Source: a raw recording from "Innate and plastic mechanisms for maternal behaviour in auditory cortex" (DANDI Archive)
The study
Isolated mouse pups emit ultrasonic distress calls, and virgin females can learn to retrieve them while co-housed with a mother and litter. The authors imaged calcium in excitatory or inhibitory neurons of female auditory cortex during tones, pup calls and altered calls, to ask how much sensitivity to calls is innate and how experience and oxytocin shape it.

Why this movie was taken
It is one of many recordings made to compare responses across sounds, cell types and pup experience; it was not chosen for what it shows. Mouse EV40 (C57BL/6) is a pup-experienced, co-housed virgin female; left auditory cortex, in vivo. One grey two-photon panel shows a calcium indicator (type not recorded) in inhibitory neurons; brighter means more calcium, which rises with firing. Pup calls morphed in tempo (changed inter-syllable interval) were played, but sound times are not stored. The clip is raw frames 134-367 of 1220, about 0.26 s apart, 0 to 58.11 s. A centred 7-frame running mean (1.8 s) blurs fast changes; 1.3 px smoothing, fixed contrast, 1.5-fold enlargement. Motion and bleaching are uncorrected; flickering grain is photon noise. Scale is not recorded; the picture may be rotated or mirrored.

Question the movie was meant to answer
Do inhibitory neurons in an experienced virgin change their calcium signal while tempo-morphed calls are played, and if so which cells and when?

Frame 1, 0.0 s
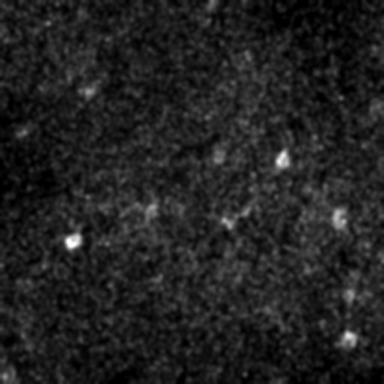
Inhibitory interneurons of auditory cortex are sparse, roughly a tenth to a fifth of cortical neurons in other work, and release GABA onto excitatory cells and each other, setting how strongly and how precisely in time the circuit answers sound. Spikes open voltage-gated calcium channels, so the indicator brightens within a fraction of a second and fades more slowly as calcium is pumped out or buffered. Pup calls come as rhythmic syllable trains, and changing the gap between syllables probes whether these cells in an experienced virgin follow a particular tempo. In related studies, pup experience and oxytocin reshape the balance of inhibition and excitation evoked by calls.

Here only a handful of labelled somata stand out from a dim felt of neurites and out-of-focus cells. A tapering, teardrop-shaped cell and a compact cell far across the field are brightest; another forms a broken ring, probably because the indicator stays out of its nucleus, and a short oblique process, probably a dendrite, runs beside a small bright body. Many neighbours are faint. The bright cells may be firing, but they may simply hold more indicator or lie in better focus. A single frame gives no baseline, so only later changes within each cell can report activity.

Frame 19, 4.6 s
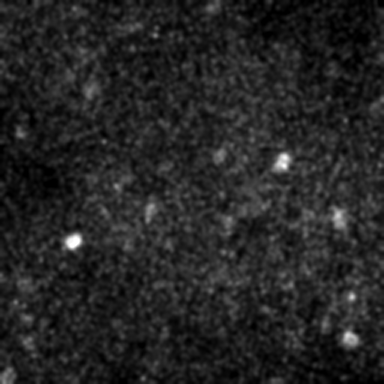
Most of these interneurons hold a steady calcium level over these 4.6 s, so no shared response has yet swept through the somata. The felt of fine neurites between them is also level until about 4.4 s, then starts to brighten, by roughly a tenth at 4.6 s, which may be the beginning of wider activity. The two brightest cells stay bright without a clear rise and fall. That fits stable indicator content or sustained firing better than a discrete evoked burst, though the averaging could hide brief events.

The small body with the oblique process loses about a third of its signal, and the process becomes hard to trace by about 3 s. Calcium being cleared after earlier firing could do this, but the loss is only about twice what photon noise would give.

The ring-shaped and teardrop cells also seem to change outline. Photon grain, which the averaging holds in place for 1.8 s, would redraw unmoving cells this much, so these outlines are not evidence of a depth shift. Without sound times, none of this can be tied to a call.

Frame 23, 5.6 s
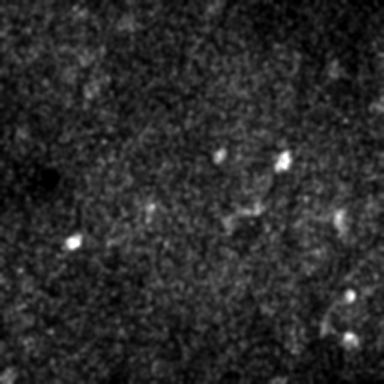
The inhibitory network brightens broadly over this second, as expected if calcium enters many cells and their neurites together. The neurite felt gains about 30% between 4.4 and 5.6 s across much of the field, while a dark unlabelled gap hardly changes. The teardrop cell gains about a third, the small soma beside it rises by well over half, and the small round body near the far edge, the soma beyond the chevron cell, more than doubles. The bent process between the central cells, probably a dendrite, stands out from the felt, and a curved neurite becomes traceable beside the round body.

The rise is selective. The compact cell, the chevron cell and the bright round neighbour of the far-edge soma hardly change, which fits recruitment of only some interneurons and argues against a large shift in depth. A small shift could still contribute, because thin neurites leave focus more easily than somata do (PMC7318612).

A call, or a change in arousal or movement, could drive such a shared rise; without sound times the movie cannot say which.

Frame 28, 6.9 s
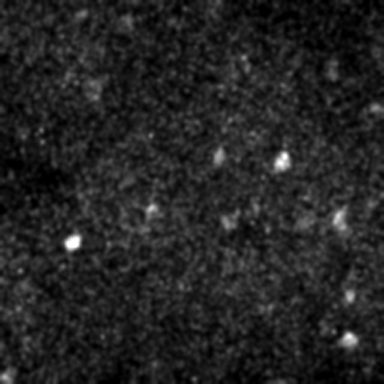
The shared calcium rise is now subsiding, as expected once firing stops and calcium is pumped out or buffered. The neurite felt has lost most of its gain by 6.9 s. The soma beyond the chevron cell peaks near 6.1 s and falls to half its rise by 6.7 s, and the small soma beside the teardrop cell follows by about 6.9 s. The bent process fades with them. The teardrop cell is slower and stays roughly a fifth above its earlier level, so the cells that rose together do not clear together.

The far-edge soma's rise and fall spans about 1.8 s at half height, no longer than the averaging window, so the underlying burst may have been much shorter. The averaging also makes its rise and fall look equally quick.

The compact cell and the round neighbour hold steady throughout, so the dimming is not a general loss of focus, although a small movement in depth could add to the fading of the thin neurites.

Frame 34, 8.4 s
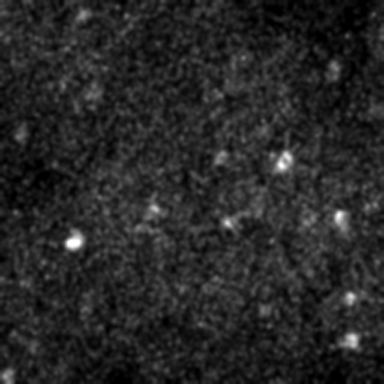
A second wave of activity is probably building through the inhibitory network. The neurite felt falls almost to its starting level at about 7.2 s, then climbs again to nearly a fifth above it by 8.4 s. The soma beyond the chevron cell regains part of its signal over the same time, and the small central body brightens modestly. The teardrop cell has remained above its early level since the first wave.

Recruitment again differs between cells. The small soma beside the teardrop cell, which joined the first wave, has fallen back and stays low, and the compact cell is unchanged.

The whole field has also slid sideways by about a tenth of a soma's width near 7.7 s. Movement of the animal could cause such a slide, so the wave may partly reflect arousal or locomotion rather than sound. The teardrop cell's momentary dark centre is within what photon grain would draw on a still cell and does not show its nucleus coming into the plane.

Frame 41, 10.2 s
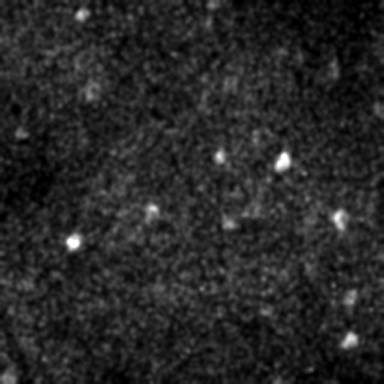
The second wave peaks and recruits its cells at staggered times, as a network of interneurons with different inputs would. The neurite felt reaches about 30% above its early level near 9 s and is already falling by 10.2 s. The soma beyond the chevron cell and the central body peak around 9 s, then fade. The teardrop cell climbs to about a third above its early level by 10 s, while the small soma beside it rises from about 8.7 s and a soma near a distant edge more than doubles its earlier signal. The soma between the centre and the compact cell gains more weakly.

This stagger means that one cell falls while its neighbour rises, so opposing changes do not rule out a shared event. The compact cell hardly changes.

A shift in depth would not readily make the cells peak one after another, but the small sideways slide shows that the tissue did move, so some contribution cannot be excluded. The wave cannot be assigned to a call.

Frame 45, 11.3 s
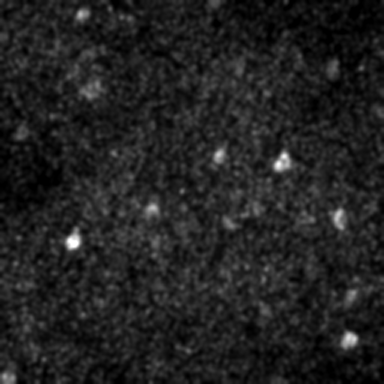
The second wave is ending, and calcium is being cleared from most of the network. The neurite felt returns to its early level by 11.3 s. The central body has lost its gain, and the teardrop cell is falling back from its peak. The soma near the distant edge peaks last, around 10.8 s, before it too starts to fade.

The small soma beside the teardrop cell is an exception: it keeps most of its signal through 11.3 s, with only fluctuations no larger than noise. Longer firing, or slower removal of a larger calcium load, would let it outlast the felt around it. Because it holds up while the felt dims, its signal is not simply light spilling in from neighbouring processes.

The compact cell remains steady. The apparent return of a dark centre in the teardrop cell and of a side lobe on the compact cell is within the photon grain and says nothing about depth.

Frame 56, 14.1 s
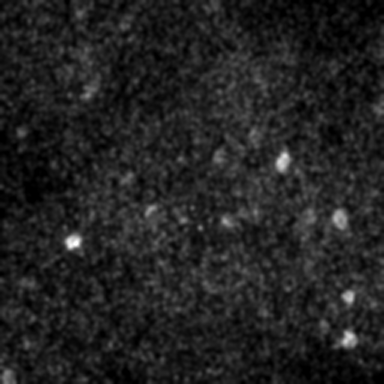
The interneurons that outlasted the second wave now clear their calcium. The small soma beside the teardrop cell stays up until about 11.8 s, then loses most of its signal by 13.8 s. The soma near the distant edge and an edge soma on the far side of the teardrop cell also fade, and the teardrop cell returns to its early level. The neurite felt is quiet throughout, so this is a decline within individual somata after the network has settled.

One cell then starts again on its own. The soma beyond the chevron cell is at its lowest until 13.6 s, then more than doubles by 14.1 s in the same place, while the round neighbour and the felt stay level. A fresh burst of firing would do this, and the averaging would soften an even faster onset. It is the same cell that brightened in the wave near 6 s.

A faint body close by also begins to emerge, so either a second cell is joining or a very local movement contributes. A fall in a stable position would favour calcium.

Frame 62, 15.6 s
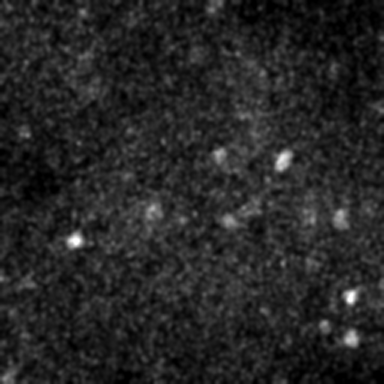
The soma beyond the chevron cell is taking on a large calcium load, most likely from a burst of firing. Its signal was only part-way up at 14.1 s; it reaches about four times its preceding level near 15.4 s and has just begun to fall at 15.6 s. The averaging could turn an abrupt step into a ramp of this length.

The faint body beside it becomes a distinct small soma and roughly triples over the same time, so two nearby interneurons appear to be active together. They may share an input, though the movie cannot show a connection. The bright round neighbour stays level, which argues against a local change of focus as the whole explanation.

The neurite felt starts to rise from about 14.3 s, reaching roughly 15% by 15.6 s, so a third, slower wave may be beginning in the wider network. The compact and teardrop cells have not joined it, and changes in the outlines of other cells are within photon grain.

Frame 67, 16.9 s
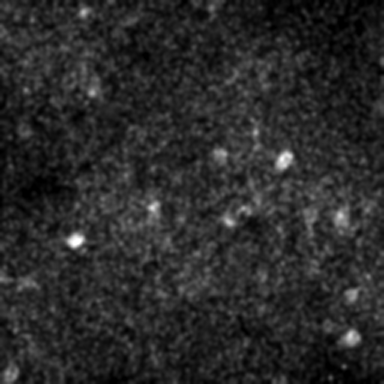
The soma beyond the chevron cell clears its calcium after its burst. It passes half its rise by about 16.1 s and is faint by 16.9 s, and the small soma beside it fades with it. The whole event lasts about 2 s at half height, close to the 1.8 s averaging window, so the firing behind it may have been briefer and the true asymmetry between entry and clearance is hidden. The round neighbour stays bright, so the fading is not general.

The wider network behaves oppositely. The neurite felt keeps climbing, to about 30% above its early level, and the soma between the centre and the compact cell begins to gain signal. These two cells are therefore not simply following the felt: their burst came at the foot of a slower wave and ended while that wave grew.

The whole field slides sideways by about a tenth of a soma's width by 16.9 s. Animal movement is thus a plausible companion of this wave, through arousal as well as through displacement of the tissue.

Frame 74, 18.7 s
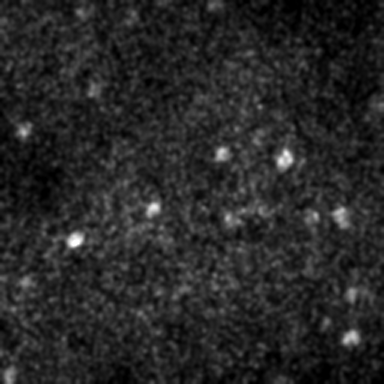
Three separate interneurons gain calcium during a wave that has spread through the neurite felt, so this looks like shared activity with selective recruitment. The felt is highest, about 30% above its early level, near 17 s, and eases to just over 20% by 18.7 s. As it eases, the soma between the centre and the compact cell climbs to about twice its usual signal. The small soma beside the teardrop cell also roughly doubles, starting after 17.4 s, and an edge soma beyond the compact cell rises over the same period.

The somata thus lag the felt. Axons and dendrites of many cells contribute to it, some from outside this plane, so it can lead any one soma, as seen among striatal interneurons in other work (PMC6338468).

The compact cell has not joined, and the soma beyond the chevron cell stays weak, consistent with calcium having been cleared. The field sits about a seventh of a soma's width to one side, so movement may accompany the wave and could alter brightness slightly, but it would not easily raise only these cells.

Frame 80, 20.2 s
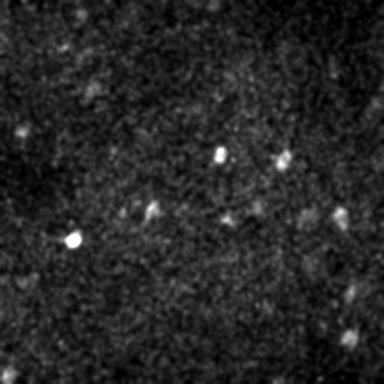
The wave now extends to more interneurons, with several somata high at once. The small soma beside the teardrop cell keeps climbing, to nearly three times its early signal, and the compact cell, steady until now, rises by more than a quarter from its level at 18.7 s. The compact cell's true peak may be higher, because much of it is clipped by the fixed contrast. The edge soma beyond the compact cell stays at about twice its usual level, and the soma between the centre and the compact cell peaks near 19.5 s before starting to fall.

The felt of neurites remains about a fifth above its early level. A common drive, such as arousal or a sound, followed by different firing and clearance in each cell, would give this overlapping but unequal pattern.

The field has returned close to its usual position, so sideways displacement does not explain the rises. The tapering tail and two-lobed outline that appear on single cells are within photon grain. A slow fall in the compact cell from here would favour calcium.

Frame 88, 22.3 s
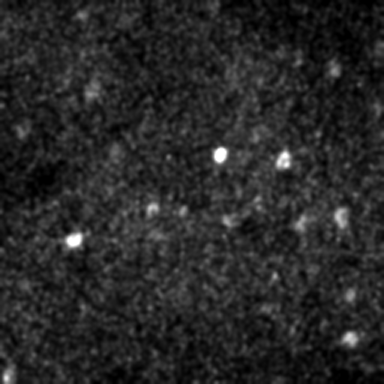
The small soma beside the teardrop cell reaches the largest calcium rise so far, as repeated firing would produce. Its signal is still climbing slowly at 22.3 s, at more than three times its early level, and its peak is clipped by the fixed contrast, so the true rise is larger. Its climb since about 17.4 s is a build-up over some 5 s rather than one brief burst.

Other interneurons take turns. The compact cell peaks near 20.5 to 21 s and has eased by about a tenth at 22.3 s, the beginning of the slow fall expected for calcium. The soma between the centre and the compact cell has fallen most of the way back, and the edge soma beyond the compact cell is falling. Meanwhile the edge soma on the far side of the teardrop cell more than doubles.

The neurite felt stays about a fifth above its early level, so the network remains active as the leading cells change. A change of focus would be expected to alter steady cells too, but the round neighbour of the far soma holds level.

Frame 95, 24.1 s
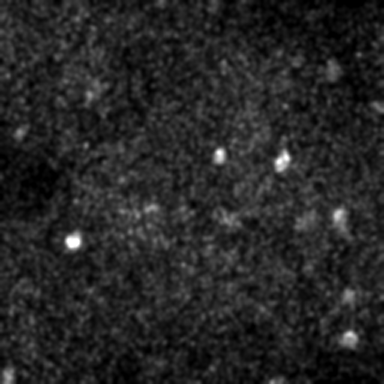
The small soma beside the teardrop cell now loses signal in place, as expected if firing has slackened and calcium is being cleared. It starts down after about 22.5 s and has lost roughly a third of its signal by 24.1 s. Because its peak was clipped, the true loss is probably larger.

The wider wave is weakening too. The neurite felt slips from about 22% to 16% above its early level, the soma between the centre and the compact cell is back near its usual level, and the edge soma beyond the compact cell has lost most of its gain. The edge soma on the far side of the teardrop cell stays high, and the compact cell holds a level above its usual one, so clearance is not simultaneous. Different amounts of continuing firing, or different calcium buffering, could produce that spread.

The teardrop cell changes little in total signal. Its shifting dark centre, and the tail that appears on the chevron cell, are no larger than photon grain would draw, so they do not weaken the calcium reading.

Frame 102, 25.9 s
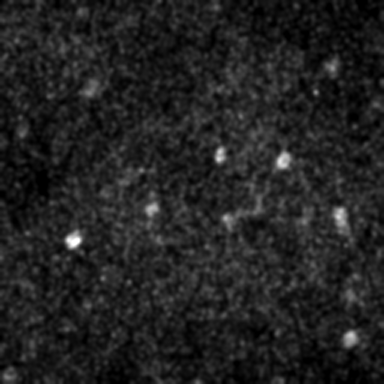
The long network wave ends here. The neurite felt falls from about 16% above its early level to almost nothing by 25.9 s, as expected when firing across many neurites stops and calcium is cleared. The compact cell loses its extra signal over the same time and returns near its usual level. With its peak near 20.5 s, that is a slow fall of about 5 s, which favours calcium as the cause of its rise.

The small soma beside the teardrop cell continues down in steps, with a brief partial recovery near 25.1 s that could be renewed firing or noise. It remains at about twice its early level, so it outlasts the felt. The edge soma on the far side of the teardrop cell also stays high.

The soma between the centre and the compact cell rises again from about 24.5 s, beyond what noise would give, so individual cells can be active as the network quiets. The bent process seems to return over the same time, but that change is within noise and does not show a shift in focus.

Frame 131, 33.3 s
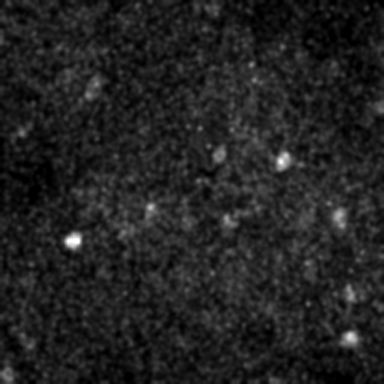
The small soma beside the teardrop cell completes a slow calcium decline. It falls to its early level by about 29.7 s and stays low to 33.3 s. With its peak near 22.5 s, the first half of the fall took about 2 s and the rest stretched over 5 s, as fast clearance followed by a tail, or by dwindling firing, would give. The compact cell stays near its usual level and the teardrop cell is steady, arguing against general bleaching.

The edge soma on the far side of the teardrop cell holds its signal until about 29 s, then fades by 32 s, another prolonged load being cleared.

Two brief events belong to single cells. A soma at the edge nearest the teardrop cell roughly doubles near 28 s and falls within a second. The small soma beside the round neighbour then roughly triples, peaking near 29 s, and is nearly gone by 30.7 s. This time the soma beyond the chevron cell does not burst with it, so the two need not fire together. The felt rises by only about 9%, so these are mostly local.

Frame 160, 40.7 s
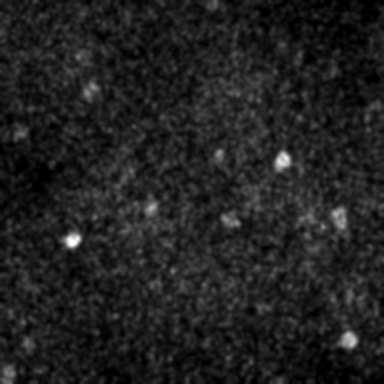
The soma beyond the chevron cell most likely fires another brief burst and clears its calcium. Its signal starts up near 34.3 s, reaches half its rise by 34.8 s, peaks at about 35.8 s at more than twice its preceding level, is back to half by 36.9 s and is faint by 37.9 s. Rise and fall are equally quick, as the 1.8 s averaging would make any shorter event, so their shape cannot by itself identify calcium.

This is the cell's third large transient, after those near 6 and 15 s, in the same place each time. The round neighbour stays bright throughout. The neurite felt stays within a few percent of its baseline, so this burst does not come from the felt or from a network wave, and a general movement is unlikely. The uneven spacing shows no rhythm and gives no link to calls.

Its signal then settles lower than before the burst, and the small soma beside the teardrop cell also stays low. No network-wide rise appears.

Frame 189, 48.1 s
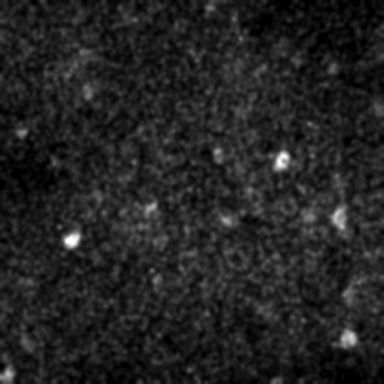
The inhibitory network is quiet over these seconds. The neurite felt stays within about 6% of its baseline, and the compact, teardrop and chevron cells show no clear calcium event. The soma beyond the chevron cell stays faint, well below its three earlier bursts.

The small soma beside the teardrop cell stays low and recovers slightly by 48.1 s, to about its level at the start of the movie, so this is not a convincing new rise. The edge soma beyond the compact cell gains roughly 40% between about 43 and 45 s and holds part of that to 48 s, which could be modest firing in one cell.

The oblique process, the teardrop cell's dark centre and the chevron outline continue to come and go, but unmoving cells seen through this photon noise would look equally changeable. This quiet stretch is useful for comparison: it shows that the earlier rises were not constant fluctuations of the recording. If calls were played here, they evoked no response large enough to survive the averaging.

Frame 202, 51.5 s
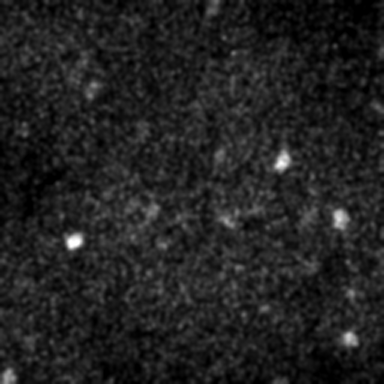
A smaller shared calcium rise passes through the network. The neurite felt climbs to about 14% above baseline near 50.2 s and is back by 51.2 s. The teardrop cell rises by roughly a third to a peak near 49.2 s, and the chevron cell by about half to a peak near 50.2 s, both beyond what noise would give. The soma between the centre and the compact cell also rises near 49.2 s and falls by 51.2 s. By 51.5 s the teardrop cell is most of the way back, while the chevron cell is still raised.

The membership has changed. The small soma beside the teardrop cell and the soma beyond the chevron cell, both strong in earlier events, stay low, and the chevron cell, little affected before, takes part. Shared drive that reaches different interneurons each time would explain this, whether from a sound or from internal state.

The small soma's brief ring shape is within photon grain and need not be its nucleus. The field is close to its usual position, so a large sideways movement does not explain the rise.

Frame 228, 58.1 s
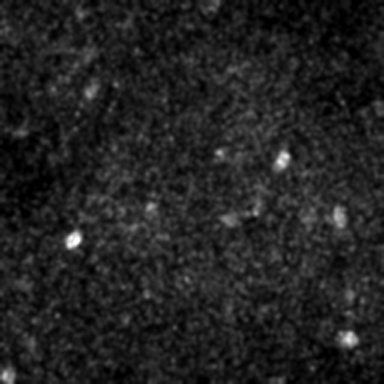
The inhibitory network ends the clip quiet. The neurite felt stays within about 3% of its baseline from 51.5 to 58.1 s, and no shared rise follows the small one near 50 s. The chevron cell loses its extra signal by about 52.5 s and the teardrop cell settles too, as expected once calcium is cleared.

The small soma beside the teardrop cell sinks nearly into the felt around 55.3 s, then returns by 57.3 s only to its low level from the start of the movie. A slight calcium change is possible, but this is far below its earlier build-up. The thin process on the teardrop cell shows best near 56.3 s, and the bent process seems to return at the end; both changes are close to the noise and do not establish refocusing.

The soma beyond the chevron cell stays faint, leaving its bursts near 6, 15 and 36 s as the clearest brief single-cell events. The compact cell remains bright, arguing against strong bleaching. Without sound times, the clip cannot show whether any cell, or the shared waves, follow call tempo.

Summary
Inhibitory interneurons release GABA and shape how strongly and precisely auditory cortex answers sound. Their spikes admit calcium, which brightens the indicator quickly and clears more slowly. Over 58 s, calcium signal rose in shared waves: the felt of neurites gained about 30% near 5.6 s and 9 s, 20 to 30% from about 16 to 24 s, and 14% near 50 s. Each wave recruited different somata. The teardrop cell joined at 5 to 10 s and 49 s, and the small soma beside it swelled from about 17.4 s to more than three times its early level near 22 s, then returned by about 30 s. The compact cell, the soma between it and the centre, and edge somata also rose between about 17 and 24 s. The soma beyond the chevron cell burst near 6, 15 and 36 s, each for about 2 s at half height, as little as the averaging allows. The compact cell stayed bright, arguing against strong bleaching. The dark centres, tails and changing outlines were no larger than photon noise would draw on still cells, so they do not show tissue moving in depth. The field did slide sideways by up to a seventh of a soma's width, mostly during waves, so small depth shifts remain possible.

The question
Yes, several inhibitory neurons changed their calcium signal, but the movie cannot say whether calls or their tempo caused it. The clearest are the soma beside the teardrop cell (about 17 to 30 s) and the soma beyond the chevron cell (near 6, 15 and 36 s). Both also brighten strongly and repeatedly in two other recordings of the same field, one with tempo-morphed and one with prototypical calls, which supports real activity. The shared waves could be evoked by sound or reflect arousal or movement; locomotion raises activity in several interneuron types in visual cortex (PMC5030095). The round neighbour's steady signal argues against general focus change. Responses shorter than the averaging window or hidden in noise would be missed.

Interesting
1. Waves in the neurite felt recruited different interneurons each time, and some somata lagged the felt. This could mean a common drive, from sound or from internal state, gated cell by cell. Confidence is moderate that the waves are neural and low for their cause, because the largest accompanied small tissue slides. Logged sounds with pupil and running measurements, plus a calcium-insensitive marker, would separate these.

2. The soma beyond the chevron cell burst three times, once at 36 s while the felt was flat, and a small soma nearby rose with it near 15 s but alone near 29 s. This could mean sparse, cell-specific input. Confidence is moderate that these are calcium events and low that they are sound-driven. Unaveraged traces aligned to many repeats of each tempo would test it.

3. The compact cell stayed bright here but was about a third dimmer in another recording of the same field, in which the teardrop cell was unchanged. Its brightness is therefore probably not just a fixed amount of indicator; it could be firing for long periods, or lie at a different depth. Nuclear filling, which in other work accompanies altered calcium handling (PMC5904127), is not excluded, since clipping could hide a nucleus. Confidence is low. A z-stack at lower gain and targeted recording would test it.

